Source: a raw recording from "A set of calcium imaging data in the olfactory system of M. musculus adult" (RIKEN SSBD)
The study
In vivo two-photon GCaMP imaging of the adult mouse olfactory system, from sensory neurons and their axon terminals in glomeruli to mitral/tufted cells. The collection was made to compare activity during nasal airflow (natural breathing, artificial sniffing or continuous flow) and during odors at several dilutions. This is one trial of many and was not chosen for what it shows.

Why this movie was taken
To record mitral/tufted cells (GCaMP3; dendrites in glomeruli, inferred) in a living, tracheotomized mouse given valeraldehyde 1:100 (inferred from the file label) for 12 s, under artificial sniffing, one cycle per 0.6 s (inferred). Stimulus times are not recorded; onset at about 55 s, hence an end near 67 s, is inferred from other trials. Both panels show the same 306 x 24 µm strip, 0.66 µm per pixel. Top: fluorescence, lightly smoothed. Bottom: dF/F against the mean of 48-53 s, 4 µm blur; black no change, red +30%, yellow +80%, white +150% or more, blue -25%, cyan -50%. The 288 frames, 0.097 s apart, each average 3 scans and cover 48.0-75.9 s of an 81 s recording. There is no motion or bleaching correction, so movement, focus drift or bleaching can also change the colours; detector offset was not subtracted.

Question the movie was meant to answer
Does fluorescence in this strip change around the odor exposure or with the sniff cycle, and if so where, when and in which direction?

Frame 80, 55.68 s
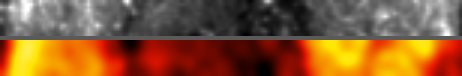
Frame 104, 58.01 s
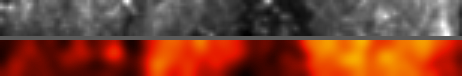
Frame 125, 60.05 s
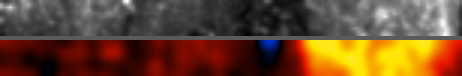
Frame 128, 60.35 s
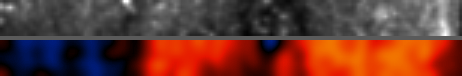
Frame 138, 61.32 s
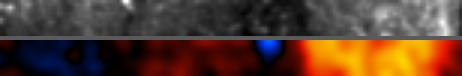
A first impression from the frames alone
Neighbouring units take opposite halves of each odor sniff. Seen: the middle dendrites start to brighten about 0.4 s after the right unit, then repeatedly rise while the right falls (55.97-56.75, 58.01-58.30, 60.05-60.35, 61.32-61.51, 63.07-63.36 and 66.66-66.96 s). The notes put the lag near 0.3 s, half a cycle. The opposite direction rules out simple stray light, bleaching or a shared focus change. Established: output cells can fire at different sniff phases, and local inhibition has been proposed to delay some of them. Inference: later-activated receptor neurons, or early inhibition followed by release, sets the lag. At exactly half a cycle, a fixed latency and a fixed phase cannot be told apart at this single sniff rate.

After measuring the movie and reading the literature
Neighbouring smell units pulse half a sniff apart
In one strip of one mouse's olfactory bulb, a middle patch of output-cell dendrites brightened about 0.3 s after the patches on either side in all 72 odor sniffs measured over four trials, so the patches took turns; why the middle one is late was not tested.

The cause of the delay is untested: no sensory-terminal movie, second sniff rate, airflow trace or GABA block was available. The timing itself is clear.

Each odor sniff lights this strip of olfactory bulb in two turns. The left and right dendritic regions brighten together; the middle one brightens as they fade. The middle lagged the right by 0.25-0.36 s in 72 of 72 cycles over 4 of 4 trials, filtered or not. Mean lags were 0.30-0.31 s in a 0.60 s cycle. These are repeats of one field, probably one animal, so the count does not extend to other odors or mice. One of the first reader's six frame pairs runs the other way, with middle falling and right rising, and 18% of frame steps are not opposite. The reader also missed that the left unit is early too.

The middle follows and does not lead. It starts 0.34-0.43 s after the right unit at odor onset and pulses last, 0.30 s after it in the main trial. The lag is present from the first sniff.

Artefacts do not explain it. All 75 middle columns are late and all right and left columns early, in every trial. Sniff-locked in-plane shift is at most 0.13 pixel; depth movement was not measured. Removing bleed strengthens the opposition; neuropil subtraction weakens it, to -0.78 at worst, without abolishing it. Slower indicator decay gives at most 0.10 s of lag. Frame averaging and filtering do not make it.

The favoured explanation, at about even odds, is a glomerulus with later sensory drive, re-triggered by each sniff. PMC8059884 reports glomerulus-specific latencies and closely matched calcium and glutamate in mitral/tufted cells. Its onset ranges are narrower than 0.3 s, and PMC6597857 finds output timing more diverse than sensory input, so circuit delay remains a serious rival. The middle was slightly low at right-unit onset in 2 of 4 trials and not in the other 2, and pulse sizes did not trade off consistently. Cell type could also contribute. A single sniff rate cannot separate a fixed delay from a fixed phase.

The record carries no paper text. The likely source, Iwata and colleagues 2017, concerns sniff-phase coding of odor identity and is known here only through citation. What is left as new is one clear, stable example of a known kind. Sensory-terminal imaging at several sniff periods, then local GABA block, would decide the mechanism.

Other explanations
1. Early inhibition by or alongside the early units, then release, about 30%. For: proposed in print (PMC6597857); in 2 of 4 trials M is slightly low around R onset (down to -0.05 and -0.04 dF/F, about 1-2 pre SD). Against: the other 2 of 4 show +0.02 to +0.08, 3-frame means are +0.04, 0.00, +0.04, 0.00; cycle amplitudes of M and R are not consistently opposed (r +0.10, -0.22, -0.40, -0.20; n = 18 each). GCaMP3 may miss inhibition from a low baseline.
2. Different cell types (mitral against tufted), about 15%. Opposite-phase firing of these types is prior knowledge, not read here. Cell type is not visible. Slower indicator decay alone is rejected: one-pole slowing of R, tau 0.1-3 s, gives at most 0.10 s of lag (a quarter cycle, 0.15 s, is the theoretical limit).
3. Motion or focus, under 2%. Sniff-locked in-plane shift is up to 0.13 px; slow drift averages up to 0.38 px. Pulses grow from 2-3% before odor to 15-29% during it. Axial motion was not measured directly.
4. Stray light or neuropil, under 2%. Removing 10-20% of R strengthens opposition (-0.94 to -0.97); subtracting the dim zone or gap weakens it to between -0.78 and -0.93, still opposed in 4 of 4. Even adding 30% of R back to M leaves r at -0.64 to -0.81.
5. Detector undershoot, under 1%. M does not mirror R at onset: R mean 0.7-1.0, M -0.05 to +0.07 in those frames, against a steady slope of -0.54 to -0.63.

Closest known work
Nearest opened: PMC8059884 (passages read). Same: glomeruli responding to one odor differ in latency at mitral/tufted tufts, and calcium follows glutamate; 10-90% peak times 300-533 ms (A184S) or 313-727 ms (A184V). Differs: glutamate sensor, slow inhalation for timing. Left as new: only this example of a unit half a 0.6 s sniff behind both neighbours, stable for 72 of 72 cycles.
PMC6597857 (passages read): artificial inhalation, diverse mitral/tufted calcium latencies beyond sensory input. Differs: mostly somata, single inhalations, no antiphase neighbours in the passages read.
PMC6397951 (passages read): glomerulus-specific onset latencies in juxtaglomerular cells, spread about 150 ms. Differs: cell type, smaller spread.
PMC8578712 (passages read): blocking postsynaptic excitation delays remaining tufted responses by about 255 ms. Differs: pharmacology.
PMC7378796 (passages read): sniff-locked input and output neurons; cites Iwata 2017.
PMC3610170 (passages read): sniff-locked glomerular output signals in anesthetized mice.
Iwata 2017 Neuron: not openable.

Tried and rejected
Stray light, neuropil, undershoot, in-plane motion, indicator slowing and duplicated frames (0 in 4 movies) were tested and rejected. Processing: the lag is not made by band-passing (72 of 72 cycles unfiltered), nor by frame averaging, since a 0.097 s frame gives about 6 samples per cycle and half of the frames alone give 0.30-0.32 s in 4 of 4 trials; normalisation cannot flip a sign, and the brightness-based test in a check shows the same opposition. The 24 um strip does limit what is seen: glomerular borders and depth are unknown. Inhibitory dip: not consistent. Amplitude trade-off: not consistent, while M pulse size varies far more than R (CV 0.30-0.42 against 0.05-0.06). Pre-odor M is opposed to L (r -0.48 to -0.71), but at 2-3% it may be movement and is not relied on. One automated M first peak in FOV1_9 caught baseline noise and was discarded.

